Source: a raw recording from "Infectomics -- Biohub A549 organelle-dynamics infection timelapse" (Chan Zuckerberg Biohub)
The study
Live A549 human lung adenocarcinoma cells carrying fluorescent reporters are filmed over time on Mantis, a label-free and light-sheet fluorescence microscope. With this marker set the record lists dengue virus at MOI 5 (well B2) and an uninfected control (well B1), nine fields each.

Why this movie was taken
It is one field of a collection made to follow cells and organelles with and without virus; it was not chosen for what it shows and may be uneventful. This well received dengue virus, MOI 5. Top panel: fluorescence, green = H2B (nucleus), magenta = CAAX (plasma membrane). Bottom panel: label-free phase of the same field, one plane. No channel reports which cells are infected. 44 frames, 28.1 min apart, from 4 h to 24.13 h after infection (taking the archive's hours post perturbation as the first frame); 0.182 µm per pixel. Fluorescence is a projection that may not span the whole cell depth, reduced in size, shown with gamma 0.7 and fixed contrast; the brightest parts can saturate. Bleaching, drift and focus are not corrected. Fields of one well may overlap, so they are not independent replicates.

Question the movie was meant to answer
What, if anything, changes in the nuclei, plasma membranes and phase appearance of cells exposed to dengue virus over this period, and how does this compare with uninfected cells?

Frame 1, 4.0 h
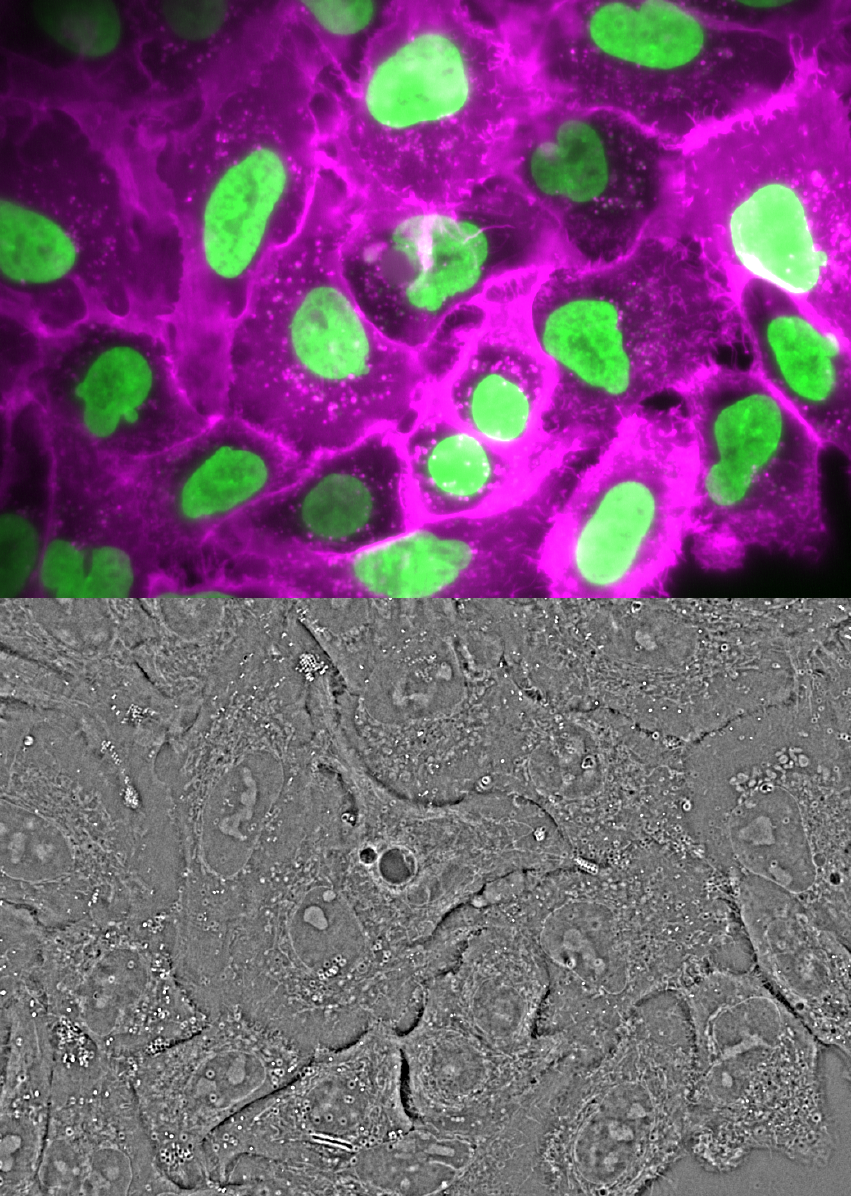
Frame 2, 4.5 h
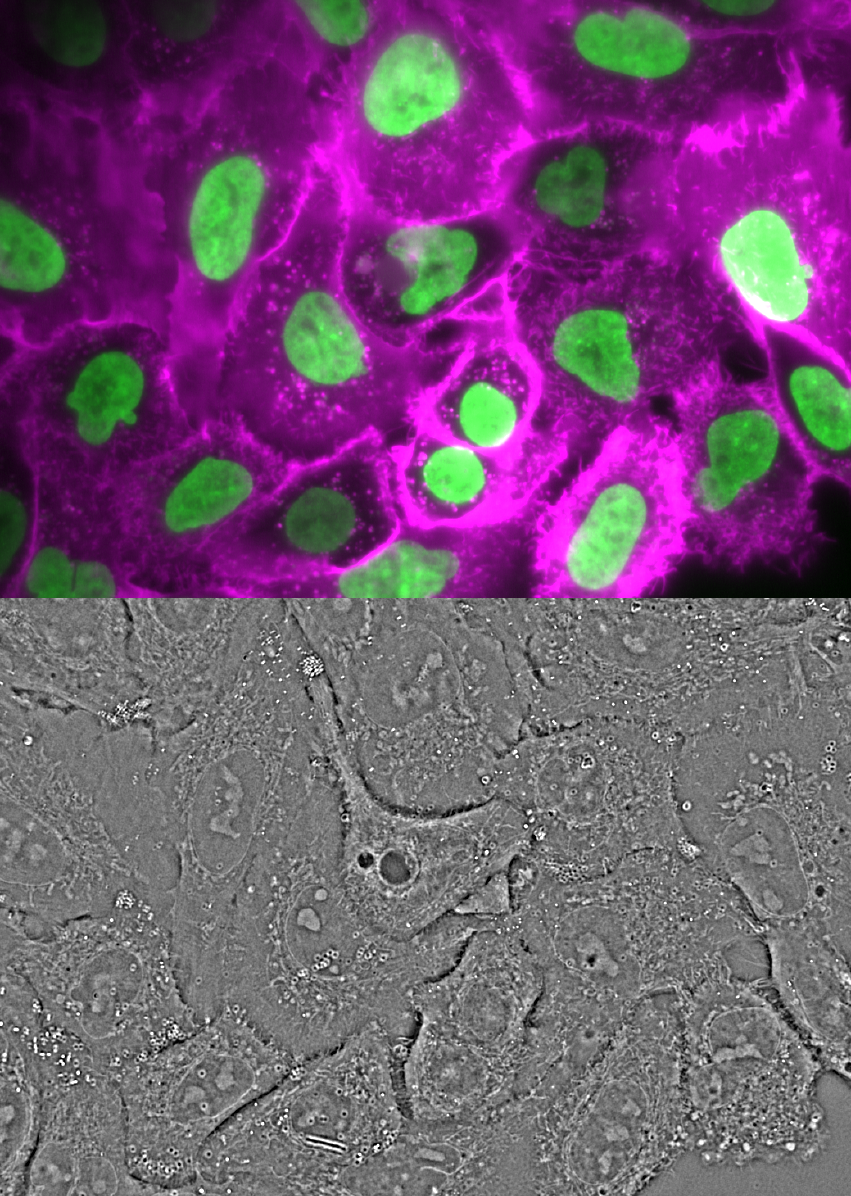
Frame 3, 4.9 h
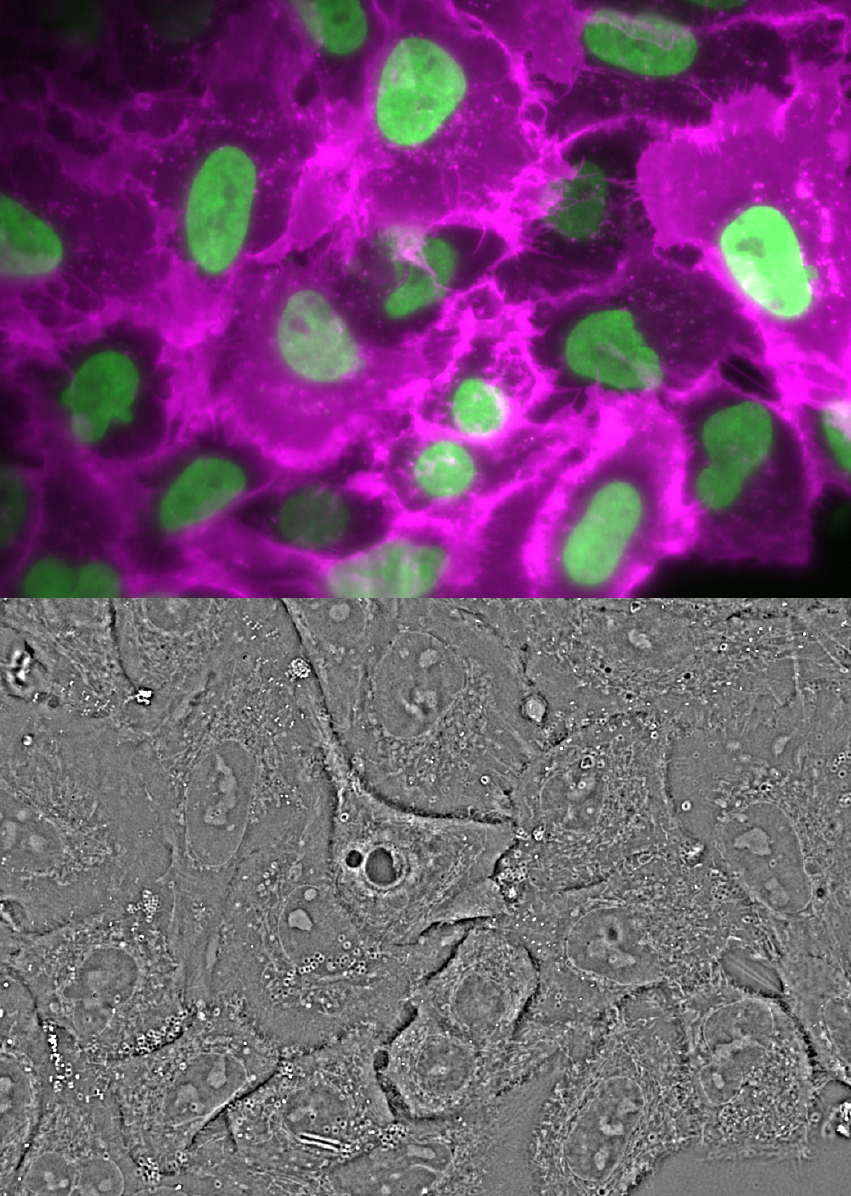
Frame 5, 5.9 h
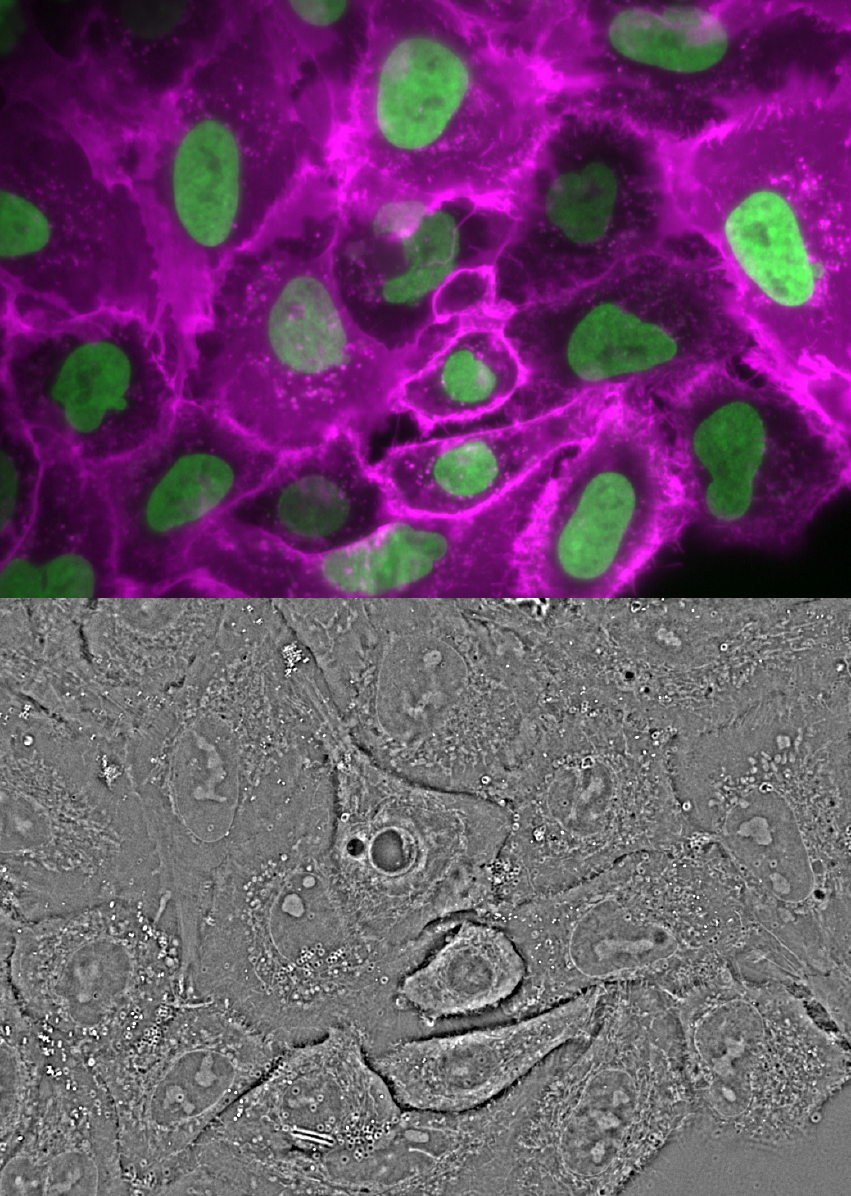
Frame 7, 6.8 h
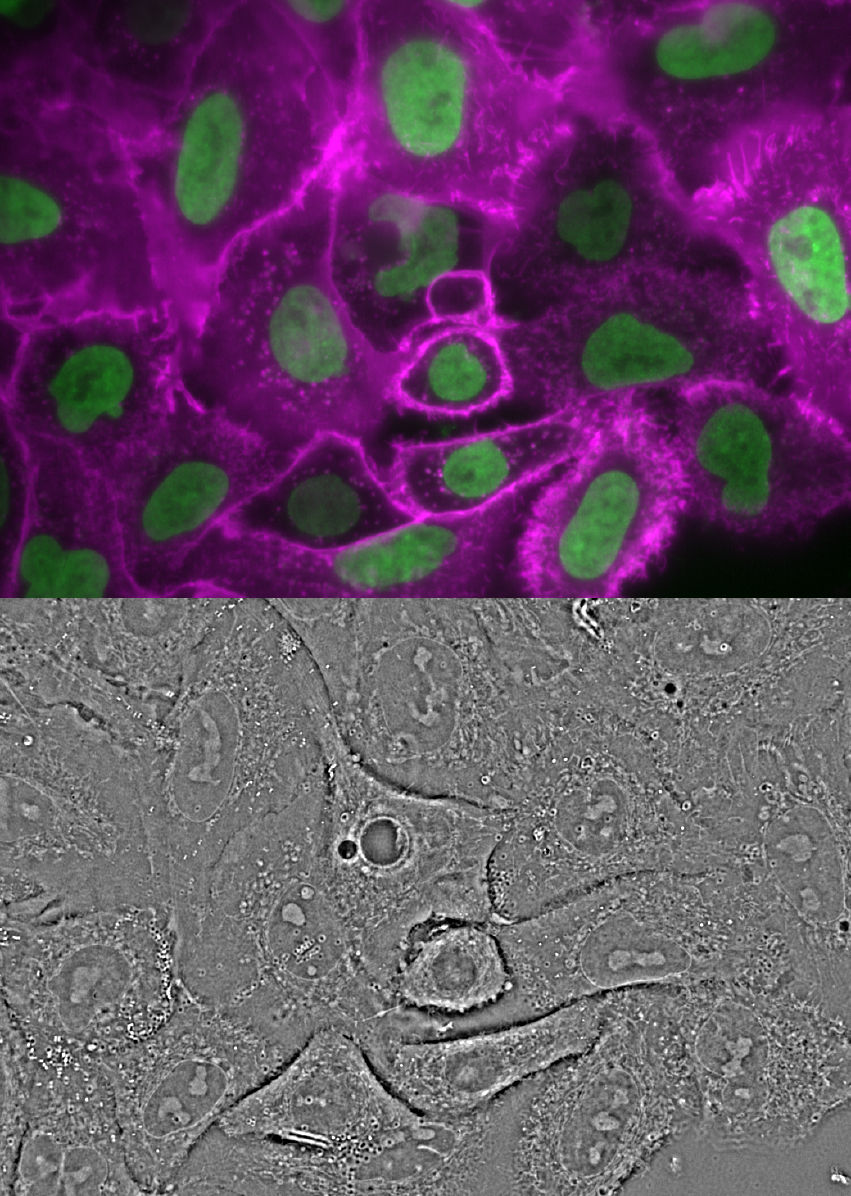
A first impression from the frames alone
A cell with a long-lived, nucleus-indenting round body enters mitosis, shows scattered chromatin, and ends with one recognisable nucleus and no body. Seen: the round body bends the H2B nucleus from 4.0 h to 17.6 h. At 18.0 h the cell is a sphere with a few scattered condensed chromatin clusters and no plate. By 19.4 h one decondensing nucleus is present, the body is no longer recognisable, and an out-of-focus mass lies beside the cell. Known: entotic hosts show crescent nuclei and can fail cytokinesis. Inference: mitotic rounding may have expelled the inclusion, or the inclusion may have obstructed chromosome alignment and division. A body leaving at host mitosis would be unusual.

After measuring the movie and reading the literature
Vacuolated cell enters division; its outcome is unclear
One cell carrying a large fluid-looking bubble went through a short mitosis and was then seen with one nucleus and no bubble, but the images capture only part of the cell's depth, so a hidden sister cell and a hidden or lost bubble cannot be told apart.

What is missing comes first. The fate of the sister chromatin and of the vacuole needs the z-stack, which these files lack. A search for histone signal at the out-of-focus mass was negative, and no sister nucleus was seen after mitosis.

One cell near the centre of this dengue-exposed field carries a smooth, phase-dark body pressed into its nucleus. It is present at 4 h and grows from about 7 to nearly 10 µm. It holds almost no histone signal; the membrane reporter exceeds its surroundings at the body's edge in only 6 of 17 measured frames, by at most 16%. A fluid vacuole is the best reading; a degraded engulfed cell is not excluded.

Chromatin condenses at 17.6 h. At 18.06 h the cell is a sphere with a row of chromosomes and one detached clump; next the projection holds only a speck; at 19.0 h, omitted from the first reader's sheet, there is one compact mass, then one nucleus. The body is no longer in the plane, and an out-of-focus mass has appeared. The sequence is largely as described, in one cell.

The favoured explanation, about 60%, is a tilted division with one daughter imaged. From frame 30 to 34 this nucleus fell to 0.31 of its histone signal, while two non-dividing neighbours kept 0.68 and 0.88. Its later size and signal resemble daughters of one ordinary division. But over the longer interval one non-dividing neighbour fell to 0.41, nearly as far as the target's 0.39. So that halving proves nothing by itself, and even the short-interval drop could come from limited depth.

Limited depth could produce the whole appearance of one nucleus and no body. The record warns of it. One of two other mitoses followed in this field also left the projection and returned as one small nucleus, a second being seen later, joined by a thread (that they are sisters is inferred). Against this, three of four other divisions examined, across three movies, showed both daughters in plane.

Expulsion of the vacuole is untested. Obstruction of chromosome alignment rests on one clump in one frame; irregular chromosomes also occur in vacuole-free mitoses here, and no delay was visible at 28-minute sampling. Failed division and death of the sister remain possible.

No second such cell was found in five other movies sampled at four frames each. Infection status is unknown, so dengue cannot be credited. The nearest paper opened reports engulfed cells, not vacuoles, with lengthened mitosis and cytokinesis defects.

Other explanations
1. Slippage or failed cytokinesis, one undivided nucleus: about 15%. For: one nucleus seen in 11 of 11 frames from 34 to 44; signal loss is not decisive. Against: smaller nucleus, short mitosis (sampled every 28 min), larger drop than 2 of 2 neighbours from frame 30 to 34.
2. Sister born and then died: about 15%. For: the mass shrinks; other dying cells are in the field. Against: no condensed H2B fragments seen, but out-of-depth fragments would not show.
3. Vacuole expelled at mitosis (can coexist with division): about 15%. For: body gone and mass appears together. Against: the mass is textured, not a smooth dark disc; a 10 µm body could sit above the plane in a sphere about 20 µm wide. Untested.
4. Vacuole obstructed alignment: about 8%. For: one detached clump in one frame. Against: irregular chromosomes also in vacuole-free mitoses here (frames 17-20); no visible delay.
5. Entotic host: about 5%. Against: no inner H2B, no consistent CAAX rim; a long-dead, degraded inner cell is not excluded.
6. Dengue effect: cannot tell; one cell, infection unknown, vacuole present at 4 h.
Rivals overlap, so the figures need not sum to one.

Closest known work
Nearest paper opened: PMC9816111 (passages only): engulfed cells inside dividing Pals1-mutant cortical progenitors, with longer mitosis (76 against 55 min), cytokinesis defects, and engulfed cells that can be released. Same: a body inside a dividing cell that may leave it. Differs: those are engulfed cells; here a fluid-looking vacuole, no visible delay, fate unseen. Left as new: only the possible loss or one-sided inheritance of a vacuole, which is not demonstrated.
Not opened (abstracts only): PMC5505699, mitosis-driven entosis; PMC4936369, Salmonella clusters block cytokinesis and give binucleate cells; PMC9267113, drug-induced fluid vacuoles in A549; PMC4872764, PMC4949487 and PMC4696517, division axis, spindle tilt and confined rounding.

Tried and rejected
Bleaching correction from automatic nuclear tracks failed: most tracks broke or merged. The two hand-picked neighbours disagree (long-interval signal 0.41 and about 0.87), so no correction is applied and the long-interval halving is not treated as proof. The texture-based mitosis finder was too noisy. Small-radius vacuole fits discarded. Crosstalk-subtracted search for a hidden sister was negative. Target masks before mitosis and at frame 38 touch the window edge, so they may include neighbouring signal; pre-mitotic values are stable across thresholds. The bright mother at left fell from 747-1003 to 169-292 in the one daughter measured (0.2-0.4), showing how variable such ratios are here.

